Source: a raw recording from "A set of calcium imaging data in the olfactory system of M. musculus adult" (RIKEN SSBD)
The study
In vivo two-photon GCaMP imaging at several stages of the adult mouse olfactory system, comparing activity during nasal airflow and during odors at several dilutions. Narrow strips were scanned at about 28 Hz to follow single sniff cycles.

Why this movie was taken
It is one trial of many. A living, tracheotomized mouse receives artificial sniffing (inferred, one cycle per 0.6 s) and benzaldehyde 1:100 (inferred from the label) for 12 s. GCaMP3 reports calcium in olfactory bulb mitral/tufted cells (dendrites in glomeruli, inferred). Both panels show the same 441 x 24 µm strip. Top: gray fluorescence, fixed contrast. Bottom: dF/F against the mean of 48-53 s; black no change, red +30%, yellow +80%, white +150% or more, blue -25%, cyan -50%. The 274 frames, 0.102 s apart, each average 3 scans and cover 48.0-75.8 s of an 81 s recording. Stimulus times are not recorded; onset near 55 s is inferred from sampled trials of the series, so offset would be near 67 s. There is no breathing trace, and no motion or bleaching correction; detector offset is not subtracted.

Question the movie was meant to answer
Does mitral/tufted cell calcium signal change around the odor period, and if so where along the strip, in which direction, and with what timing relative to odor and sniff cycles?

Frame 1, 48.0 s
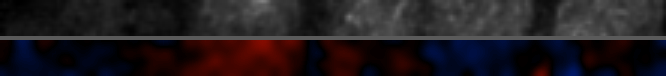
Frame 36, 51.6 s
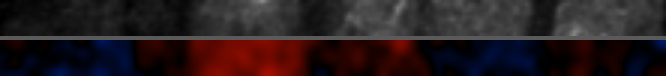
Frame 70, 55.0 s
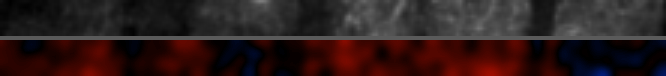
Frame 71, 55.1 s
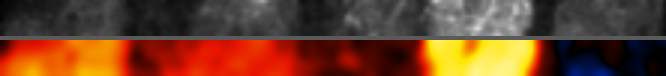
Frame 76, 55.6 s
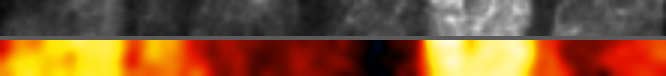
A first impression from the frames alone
The glomeruli best driven by airflow are the ones benzaldehyde first excites and then silences. Seen: before the odor only these two glomeruli cycle strongly (about 10-16%, every 0.6 s). At onset they rise briefly (near 60% and 40%), fall below baseline by 55.9 s, then stay 25-35% down with little or no rhythm. Glomeruli with weak or no airflow rhythm are excited for the whole odor period. Established: some receptor neurons respond to airflow, and interneurons can suppress mitral/tufted output. Inference: odor removes the airflow signal from these glomeruli, through inhibition, receptor desensitization after a strong first volley, or antagonism. The first volley argues against pure antagonism from the outset. With two suppressed glomeruli, the match could be chance.

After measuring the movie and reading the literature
Odor briefly excites, then silences airflow-driven glomeruli
In one strip of one mouse's olfactory bulb, the two glomeruli most strongly paced by plain airflow fell well below their resting level during benzaldehyde in all four repeat trials, usually after a short initial burst, but two glomeruli are too few to show that airflow pacing predicts silencing.

Before odor, G3 and G4 follow artificial sniffing most strongly (rhythm 0.127 and 0.121 dF/F in the main movie). G1 also cycles in all four trials, at 0.029-0.041 and nearly opposite phase, which the first reader missed.

When benzaldehyde arrives, G3 and G4 jump (+0.58, +0.40), cross below baseline within about 0.8 s and settle at -0.30 and -0.25, while the other four glomeruli are excited. Counting all movies, suppression is seen in 8 of 8 glomerulus-trials and a clear burst in 7 of 8; G4 of movie 14 has none. Both stay depressed to the end of the excerpt, almost 9 s after the presumed offset, so the effect is not confined to the odor. G5 keeps a stronger rhythm after odor than before, suggesting lingering odor (inference).

The tests that the broad claim needs (blank valve, no airflow, other fields and odors, receptor-terminal imaging) cannot be run here. Those that can be run are mixed. Against a general rule, G1 is excited in 4 of 4 trials, and outside G3 and G4 rhythm does not predict odor response consistently. Four repeats of one field do not raise the sample above two glomeruli.

What does the fall contain? Level tracks remaining rhythm with a positive sign in 8 of 8 cases, weakly in some. If calcium transients paced by airflow simply stop, the signal should drop by an amount set by their size and decay. Taking decay from the fall itself, 6 of 8 cases reach the prediction, but that is partly circular. With an independent decay from G1 or G5 at offset, G3 falls further than predicted in 3 of 4. Loss of airflow-locked drive therefore explains a large part, and probably not all, of the suppression. Since only ongoing activity can be lost, seeing suppression in active glomeruli is partly expected; PMC6597857 makes this point for GCaMP.

Seen: burst, fall, lost rhythm, persistence. Untested: why these two are silenced, and whether receptor adaptation, inhibition or antagonism does it. PMC8059884, the nearest paper opened, found suppressed mitral/tufted calcium nearly always accompanied by reduced glutamate, which favours reduced excitatory drive in another preparation.

Motion, blur and averaging are unlikely causes: neighbours change in opposite directions in the same frames and trials repeat, although movie 15 was not registered. The probable source paper (Iwata 2017, inferred) could not be read. The judgement is a reproducible example of known odor suppression, with a link to airflow that remains a two-glomerulus coincidence until tested.

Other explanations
1. A general rule that airflow-driven glomeruli are silenced by odor (about 10%). For: the two suppressed are the top two of six by rhythm, chance 1 in 15 if an arbitrary pair were suppressed (inference). Against: n = 2 in one field; G1 excited in 4 of 4; no consistent relation outside the pair in 4 of 4. Needs many fields and odors; cannot be run.

2. Observability: suppression can be seen only where there is ongoing activity to lose, and airflow rhythm marks one kind of it. This could produce the association without any rule. Supported in principle by PMC6597857; not tested here, since tonic activity was not measured.

3. Lateral inhibition, for example from G5. For: opposite signs in adjacent glomeruli and a delay of about half a second. Against: G3 was lower after offset in 4 of 4, when G5 had fallen (main 1.29 to 0.35). Lingering odor could rescue it: the G5 rhythm was 0.144 after odor against 0.013 before (main). Open.

4. Receptor-neuron adaptation or block. For: burst, then a fall and slow recovery. Against: nothing decisive. Open.

5. Antagonism or inverse agonism from the outset. Against: burst in 7 of 8. The exception, G4 in movie 14, does not exclude it.

6. Image artefact (under 5%). Against: opposite signs in neighbours, the burst, 4 of 4 trials. Caution: apparent shifts up to about 3 px (2 um), one failed match in movie 14, and registration of movie 15 was not completed.

7. Change of airflow at the valve. G1, G2 and G5 still cycle at 1.67 Hz, so sniffing did not stop; a change of flow rate is untested.

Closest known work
Nearest: PMC8059884 (opened, passages read), Moran et al. 2021. Same: suppressive and biphasic odor responses in mitral/tufted glomeruli (biphasic glutamate in 3.5% of pairs); suppressed calcium nearly always accompanies reduced glutamate; adaptation and receptor-level inhibition suggested. Differs: no ranking by airflow rhythm in the passages read. Left as new: only the coincidence, in two glomeruli of one field, of strongest airflow rhythm with burst-then-suppression.

PMC6597857 (opened, passages read), Short and Wachowiak 2019. Same: odor suppression of ongoing activity, and detection by GCaMP depends on baseline activity. Differs: 0.25 Hz inhalation, few clean-air responses.

PMC13116878 (opened, passages read). Same: partly airflow-driven basal activity lets odors act by decreases. Differs: slow basal measure.

PMC11908152 (opened, passages read). Same: mitral/tufted glomeruli suppressed by odor. Differs: concentration series and inhibition model, no airflow test seen.

PMC7335155 (opened, passages read). Receptor-neuron antagonism in mixtures; differs in stimulus and cell type.

PMC7378796 (opened, passages read). Sniff-locking in receptor and projection neurons; no such link in the passages read.

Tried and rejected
Claim that losing airflow transients fully accounts for the depth: dropped, because with an independent decay time G3 fell further than predicted in 3 of 4 trials. The offset decay is itself uncertain, since rhythm continues in G1 and G5.

All-column correlation as evidence of a rule: dropped.

Phase delay of the residual G3 rhythm of about 60-90 degrees: seen, not used; tiny and possibly mixed with light from neighbours.

Column correlation within G3 and G4 (-0.21 to -0.98): confounded by offset and neuropil dilution.

Movie 15 in a check failed; its signals were rerun in a check, its registration was not.

Projection and averaging: each frame averages three scans and the colour panel is blurred by 4 um. At 0.6 s per cycle this slightly lowers the rhythm but cannot create opposite responses in glomeruli many micrometres apart. A baseline fixed at 48-53 s makes dF/F negative only if fluorescence truly falls, as it does in the gray panel. The excerpt ends at 75.8 s, so full recovery is unseen. Unsubtracted detector offset makes all colour dF/F too small.

